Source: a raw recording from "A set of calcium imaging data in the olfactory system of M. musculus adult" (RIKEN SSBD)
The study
In vivo two-photon GCaMP imaging of the adult mouse olfactory system, from sensory neurons to mitral/tufted (M/T) cells, comparing activity during nasal airflow and during odors at several dilutions.

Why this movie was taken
It is one trial of a concentration series that includes blank trials and benzaldehyde- or valeraldehyde-containing mixtures. Here a living, tracheotomized mouse gets a mixture containing benzaldehyde, 1:300 (name and dilution inferred from the file label; proportions unknown), with artificial sniffing, one cycle per 0.6 s (inferred). GCaMP3 reports calcium in M/T cells (dendrites in glomeruli, inferred). Both panels show the same 509 x 24 µm strip, 0.66 µm per pixel. Top: fluorescence, gray, lightly smoothed. Bottom: dF/F against the mean of 48-53 s, 4 µm blur: black no change, red +30%, yellow +80%, white +150% or more, blue -25%, cyan -50%. 207 frames, 0.106 s apart, each the mean of 3 scans, cover 48.0-69.8 s of a 73 s recording. Stimulus times are not recorded; onset at about 55 s is inferred from other trials. The strip is narrow, with no motion or bleaching correction and no offset subtraction; the trial may be uneventful.

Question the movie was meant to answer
Does M/T-cell calcium change around the odor period, and if so where, when and in which direction?

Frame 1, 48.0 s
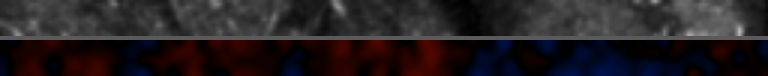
Mitral and tufted cells, the output neurons of the olfactory bulb, are being followed here through GCaMP3, which brightens as calcium enters their dendrites. Each normally sends one apical dendrite into a single glomerulus, where axons of sensory neurons sharing one odorant receptor release glutamate onto it. Periglomerular and short-axon cells restrain that input, and granule cells inhibit the lateral dendrites, so an odor can raise calcium in some glomeruli and lower it in others. Airflow alone can also drive sensory neurons, some of which are mechanosensitive, so sniffing without odor probably keeps part of this circuit active. The trial asks what a benzaldehyde-containing mixture adds to or subtracts from that state.

The strip crosses several patches of fine-textured neuropil, probably the dendritic tufts of neighbouring glomeruli, with thin bright processes between some of them and a wide dim gap that may be a vessel or unlabelled tissue. Before the inferred odor onset, the cells are near baseline: calcium signal is modestly above the reference mean in neuropil on one side of the gap and slightly below it in the large patch on the other. This could reflect ongoing sniff-driven activity, but a single frame cannot separate that from noise or slight tissue movement.

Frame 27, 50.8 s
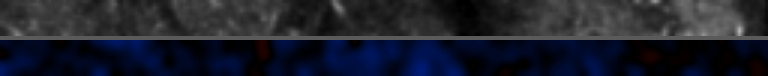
The mitral and tufted cells stay in their pre-odor state, and GCaMP3 already pulses at the inferred sniff rhythm with no sustained rise or fall in any glomerulus. Neuropil on the larger side of the dim gap peaks about every 0.6 s, near 48.1, 48.7, 49.3, 49.9 and 50.5 s, and sinks between peaks, most recently at 50.8 s. The swings are small, roughly 5-10% either side of reference. The patches beyond the gap swing about half as much or less, so the side-to-side difference at 48.0 s was momentary, not a lasting difference in activity.

Because neighbouring tufts change together, a shared cause is more likely than independent glomerular activation. Each artificial sniff probably drives sensory neurons and briefly loads the dendrites with calcium. The tissue shows no sideways movement at this rhythm, but pulsation in depth would look similar. Any odor response must outlast or exceed this fluctuation.

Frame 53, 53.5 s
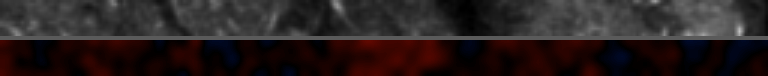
The mitral and tufted cells are still in their pre-odor state, and the sniff-paced rhythm continues unchanged. Neuropil on the larger side of the gap peaks near 51.1, 51.7, 52.2, 52.9 and 53.5 s and dips between, so each trough at 51.4, 52.0, 52.6 and 53.2 s is followed by recovery within about 0.3 s. The tuft nearest the gap on this side swings most, about 8% either way. Beyond the gap the first patch pulses about half as strongly and slightly later, and the far-end patch barely pulses. No glomerulus holds a change in either direction.

This regular cycle supports airflow-driven input: each sniff would briefly excite sensory neurons, glutamate would load the tufts with calcium, and the signal would fall before the next sniff. Different strength and timing among glomeruli could reflect different airflow sensitivity of their sensory axons. Sniff-linked movement in depth could have the same period, so calcium is not proven.

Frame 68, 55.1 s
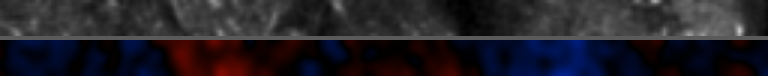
The mitral and tufted cells are still mostly in the sniff rhythm, but one glomerulus may be starting to depart from it. Its dendritic tuft, the rounded patch between a dark cleft and a thin bright process on the larger side of the gap, reaches about 7% above reference at 54.7 s, stays near baseline at 54.9 s when its neighbour sinks to about -8%, and is again about 6% up at 55.1 s, little more than 10% in its brightest parts. That is only just beyond its earlier departures from the shared rhythm. Neighbouring tufts dip as usual at 53.8, 54.4 and 55.0 s, one inferred sniff apart.

A rise confined to one glomerulus would fit early odor-driven glutamate release from sensory axons sharing a receptor, and its timing is close to the inferred onset, but it is too small to call a response yet. The first patch beyond the gap is about 6% below reference; local interneurons could be inhibiting it, but the dip is no deeper than its earlier sniff troughs. Both changes need to persist across further sniffs.

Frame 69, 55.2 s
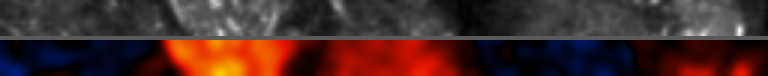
The mitral and tufted cells now respond strongly, and more than one glomerulus is involved. Within one 0.1 s step, the tuft that had been slightly raised jumps to about 45% above reference, up to 65% in places, far beyond the earlier rhythm. The rise fills the tuft and stops near its dark-cleft border, and its fine processes brighten in the raw fluorescence. The tuft between it and the gap reaches about 20%, and the patch at the far end beyond the gap rises unevenly, by less than 10% on average.

This abrupt, glomerulus-bounded rise is hard to explain by tissue movement alone. It falls where the next sniff was due, so an odor-laden sniff probably made many sensory axons release glutamate together, with dendritic depolarization opening calcium channels. Shared input and, as known from other work, electrical coupling between sister cells could explain why the whole tuft rises at once.

The intervening patch beyond the gap and the neuropil at the opposite end stay slightly low. The former's dip is easing, which weakens my inhibition reading.

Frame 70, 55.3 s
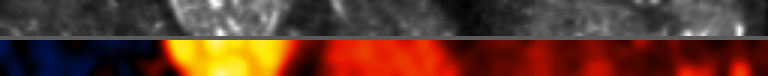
The odor response keeps building and reaches more glomeruli about 0.1 s after the first jump. The leading mitral/tufted tuft climbs to roughly 80% above reference, higher in places, still bounded by its cleft, while the tuft beside it rises less, to about 40%. Calcium is therefore still entering faster than it is cleared, with GCaMP3's slow kinetics probably smoothing the rise.

The patch beyond the gap turns from slightly low to about 10-20% above reference, brightening in raw fluorescence too. Its earlier dip was therefore not sustained inhibition, as I had suggested. Its lag could reflect sensory axons with less sensitive receptors, which reach threshold later in the sniff, or slower recruitment through external tufted cells. The weak, diffuse rise extends into the gap's edge, so out-of-focus neuropil or tissue movement may contribute. Neuropil at the opposite end stays slightly low, arguing against a brightness change across the whole strip.

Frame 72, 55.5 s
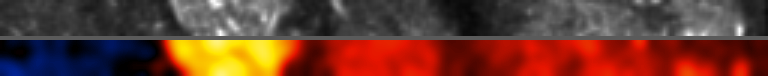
The response is now spreading across glomeruli more than growing in the one that led it. In the patch beyond the gap, mitral/tufted dendrites load quickly, from about 10-20% to roughly 30% above reference by 55.4 s, and then hold. The leading tuft stays near 80% and its neighbour at about 30-40%, so calcium entry and clearance there are roughly balanced, or GCaMP3's slow decay is hiding a fall in input.

This staggering, with the late patch about 0.2 s behind the leader, fits sensory inputs of different sensitivity or mixture components reaching receptors at different times. Slower recruitment through external tufted cells remains possible. The late rise holds for two frames and fills the textured neuropil, so out-of-focus light now seems a less likely sole cause.

Neuropil at the opposite end sinks slightly further below reference while the others are high. Lateral inhibition through interneurons could do this, but the drop is no larger than the pre-odor dips.

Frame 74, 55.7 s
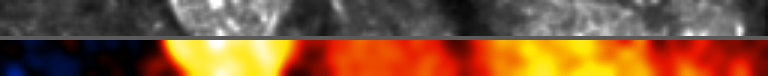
The glomerulus just beyond the gap now gets a second, stronger calcium rise. Its mitral/tufted tuft edges up at 55.6 s, then jumps from roughly 30-40% to 60-80% above reference by 55.7 s, its fine processes brightening in raw fluorescence. The jump weakens sharply at the border with the far-end patch, which stays near 30%, so these are probably separate glomeruli with different inputs.

This step comes about half a second after the first jump, close to one inferred sniff. A second odor-laden sniff, adding to calcium left from the first, could recruit this glomerulus strongly; delayed excitation through external tufted cells remains possible. My earlier 0.2 s lag therefore described only its weak first phase.

The leading tuft climbs modestly to about 90-100%, and its neighbour to about 40%, so the earlier plateau was a pause rather than the peak. Neuropil at the opposite end drifts back toward baseline, which weakens the case for sustained lateral inhibition there.

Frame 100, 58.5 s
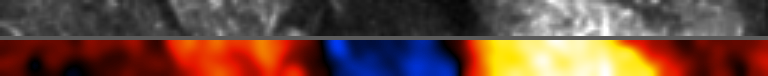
The glomeruli now follow different courses, and sniffing paces all of them. The tuft just beyond the gap adds calcium over the first sniffs: its core reaches 150% above reference by 56.4 s and the whole tuft averages 120-130%, swinging with each sniff up to 140% and back to about 105-115%. In other mitral/tufted glomeruli, glutamate input can likewise facilitate over successive inhalations [PMC8059884], and GCaMP3's slow decay would help it sum. The original leader weakens sniff by sniff, its peaks falling from 106% to about 70% and its troughs from 72% to 37%, the low at 58.5 s being one such trough. Receptor adaptation or presynaptic inhibition could do this.

The tuft between them loses its 40% rise over about 1.3 s and sinks, still pulsing, to about 10% below reference. In a no-odor trial of the same field it also rises at this time, to about 30%, so airflow at the valve or trace odor may cause part of that first rise. Periglomerular or short-axon cells recruited by active neighbours could now hold it down, but the drop must persist beyond a sniff trough. The opposite end turns positive, averaging about 10% with its own pulses, so my suggestion of inhibition there finds no support.

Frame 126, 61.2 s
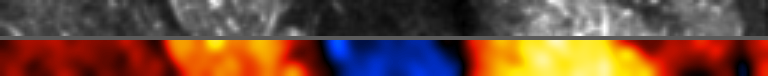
The tuft between the two excited glomeruli now meets the test I set: averaged over each sniff, its mitral/tufted cells sink steadily from about 8% to 16% below reference, and even their sniff peaks stay below baseline. The pulses themselves shrink to about 4-6% from about 15% before odor, as if each sniff now delivers less input. A sniff trough or strip-wide dimming cannot explain that, because its neighbours stay high and pulse strongly. In a no-odor trial of the same field this tuft stays raised during these seconds, so the suppression probably depends on odor. In other mice, falls in mitral/tufted calcium nearly always came with less glutamate on their dendrites [PMC8059884], so reduced release or gated external tufted-cell drive is as likely as direct inhibition by periglomerular, short-axon or granule cells. A slight focus change may exaggerate the drop, deepest along the dimmed thin process at its edge.

The leading tuft swings about 30% with every sniff while its average eases from about 54% to 40%, fitting adapting input. The tuft beyond the gap also pulses and eases, from about 120% to 100%, and its last sniff peak, at 61.2 s, reaches only 95%. The opposite end stays about 10% raised.

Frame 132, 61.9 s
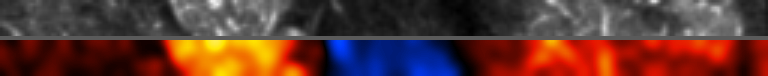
The most strongly excited glomerulus now loses its drive, while the leader keeps pulsing. In the tuft just beyond the gap, mitral/tufted calcium falls in every step, from about 95% above reference to about 30%, and to 10-15% at the edge nearest the gap. The fall has a time constant near 0.6 s and shows no rebound with the next sniff, so calcium entry has probably nearly stopped and the rest is clearance and GCaMP3 decay. The end of the stimulus explains this best: in other trials of the series, including a no-odor one, raised signals also fall at about 61.2-61.8 s, although no stimulus time is recorded.

The leading tuft dips to about 26% at 61.5 s and returns to 61% at 61.8 s on the next sniff, only slightly higher than its recent peaks. Strip-wide dimming is therefore excluded. The far-end patch stays mildly raised and gains slightly, to about 25%.

The tuft between them remains about 13-19% below reference. Its strongly excited neighbour has not yet returned to baseline, so this interval cannot show whether the suppression depends on that neighbour.

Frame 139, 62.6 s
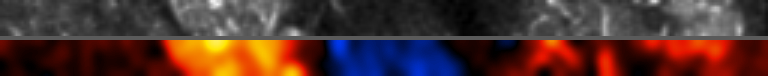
As the strongest glomerulus loses its odor-evoked calcium, its neighbours begin to recover. In the leading tuft, the sniff trough rises from about 26% to 47% above reference at 62.1 s and the next peak reaches 81% at 62.4 s, well above its recent 55-60%. This is a rebound in mitral/tufted activity, not just another pulse. Falling odor concentration could release its sensory axons from adaptation, or less activity beyond the gap could reduce inhibition between glomeruli.

The suppressed tuft eases at the same time, from about 17% below reference to 4% below at 62.3 s, then returns to about 12% below. Its sniff-driven pulse, nearly flattened before, is back near its pre-odor size, so suppression is starting to lift. The far-end patch also pulses higher, to about 33%.

The tuft just beyond the gap shows no rebound with that peak. Its background neuropil sinks to about 10% above reference or less while fine processes keep roughly 35%. Local calcium clearance probably differs, or these processes receive residual input.

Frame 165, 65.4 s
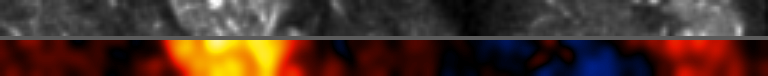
The suppression of the intervening tuft keeps lifting, while the glomerulus just beyond the gap slides from excitation toward a deficit. Averaged over sniffs, mitral/tufted calcium in the intervening tuft climbs from about 10% below reference to near baseline. Pulses of 10-14% ride on this recovery every 0.6 s, their peaks crossing baseline from about 63.5 s and reaching 6% above at 65.4 s. The leading tuft holds its rebound, averaging about 65% and swinging between roughly 52% and 78%, before easing slightly. Because the leader stays this active, its activity alone cannot sustain the suppression; slow inhibition linked to the other neighbour, or to odor itself, fits better.

Beyond the gap, fine processes return to baseline at different times, one by about 63.7 s and others only near 65.4 s, and neuropil between them sinks about 10% below reference. Simple GCaMP3 decay should stop at baseline, and this tuft no longer pulses with sniffs, so delayed inhibition or adapted sensory axons may now reduce resting activity. These processes were also faint before odor, so their fading fits calcium leaving them. The far-end patch eases from pulses near 30% to about 20%.

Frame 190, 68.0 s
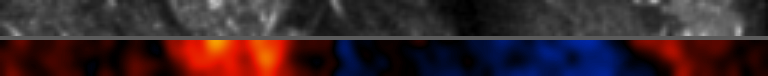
The odor response is winding down, but each glomerulus ends differently. In the leading tuft, mitral/tufted calcium declines sniff by sniff, its peaks falling from about 68% to 47% above reference and its troughs from 46% to about 30%, staying highest along a few processes. Lingering odor or airflow probably still drives these cells, but more weakly. The far-end patch also pulses and drops from about 20% to about 10%.

The intervening tuft now swings evenly around a level just above baseline, from about 9% below at its first troughs to 10% above by 67.2-67.7 s, every 0.6 s. Its sustained suppression has therefore ended, and its sniff response is back to its pre-odor size.

The tuft just beyond the gap settles about 9% below reference, up to 14% in places, and does not pulse while the others do, so strip-wide dimming or shared tissue pulsation cannot explain its state. Adapted sensory axons, presynaptic inhibition or reduced M/T excitability after strong firing could explain it. A local focus shift is still possible, though its faint processes look much as they did before odor.

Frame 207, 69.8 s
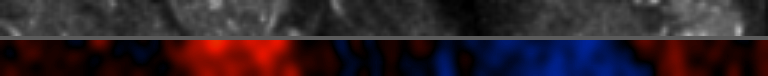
The glomeruli settle back toward sniff-paced activity, but not all to their starting level. The intervening tuft, once suppressed, swings from a few percent below baseline to 12-14% above it, peaking near 68.4, 69.0 and 69.6 s, one inferred sniff apart and about as strongly as before odor. Its mitral/tufted cells have probably regained airflow-driven input now that suppression has lifted. The leading tuft and far-end patch pulse too, while the leader's peaks decline from 41% to about 31% and it ends in a trough near 20% above reference, so residual drive is fading.

The tuft just beyond the gap stays about 9-10% low without clear pulses, although it pulsed weakly before odor. Adapted sensory axons or lingering inhibition could remove its resting sniff input; a focus shift remains possible.

Overall, calcium changed around the inferred odor period in opposite directions: prolonged excitation in the leader, strong excitation then a small deficit beyond the gap, and brief excitation then reversible suppression between them. One trial without stimulus times cannot attribute these changes to benzaldehyde itself.

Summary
Mitral and tufted cells receive glutamate from sensory axons in their glomeruli, while local interneurons restrain them. From 48 s to about 55 s, GCaMP3 reported only small pulses, within about 10% of reference, repeating every 0.6 s, the inferred sniff cycle. One glomerulus was slightly raised from 54.7 s and jumped at 55.2 s to about 45% above reference, then 75% at 55.3 s. Its neighbour reached about 20%, then 34%, and the glomerulus beyond the gap followed in two steps, at 55.3-55.4 and 55.7 s.

Their courses then diverged, with sniff pulses riding on them. The leader peaked near 105%, weakened to about 40% on average, rebounded to about 65% around 62.2 s and ended near 20-30%. The glomerulus beyond the gap averaged 100-130% (core above 150%) until about 61.2 s, fell with a time constant near 0.6 s, and from about 66 s lay roughly 9% below reference without sniff pulses. The tuft between them lost its rise within about 1.3 s, sank to 16% below reference by 60-61 s with flattened pulses, and recovered from about 62.2 s. Probably receptor-specific excitation, reduced input or interneuron inhibition, and slow after-effects combined to produce these patterns.

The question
Yes: mitral/tufted calcium changes around the inferred odor period, in both directions and differently by glomerulus. The frames at 55.2 and 55.7 s show staggered excitation, far above the fluctuation at 48.0 s. The frame at 62.6 s shows the leader still excited while its neighbour is below reference, and 69.8 s shows recovery there but a small deficit beyond the gap.

A no-odor trial of the same field helps separate causes. There the leader and the glomerulus beyond the gap show no rise, so their excitation probably depends on odor. The intervening tuft and the opposite end, however, rise about 30% from 55.3 s, so part of the intervening tuft's first rise may come from airflow at the valve or trace odor. That tuft then stays raised rather than sinking, so its suppression also looks odor-dependent. All tufts in that trial drift several percent low at the end, so the size of the deficit beyond the gap is uncertain; its loss of pulses is not seen there. Stimulus times and benzaldehyde alone are still missing.

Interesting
First, the intervening tuft switches from excitation to suppression, and its sniff pulses shrink to about a third. This could be inhibition, but in other mice such falls nearly always came with less glutamate on the dendrites [PMC8059884], pointing to weaker input. I am moderately confident in the suppression, though a thin process at its edge dims and returns with it. Glutamate imaging with a structural marker, and GABA-receptor blockade, would test this.

Second, the glomerulus beyond the gap gains most of its calcium about half a second after the leader. A second sniff, lower receptor sensitivity or external tufted-cell recruitment could explain this. The delay is clear, its cause is not. Recording airflow, varying sniff interval and dilution, and imaging sensory axons would separate these.

Third, as that glomerulus declines, the leader rebounds and the intervening tuft recovers within about a second. Release from inhibition between glomeruli, or falling odor concentration relieving adaptation, could do this. Measuring odor in the nose and silencing one glomerulus would separate them.

Fourth, fine processes beyond the gap keep about 35% while surrounding neuropil falls to about 10% or less (62.4-62.6 s). Individual dendrites may differ in input or calcium clearance. Confidence is low, because focus shifts or background light could mimic it. Sparse labelling with volumetric imaging would test it.

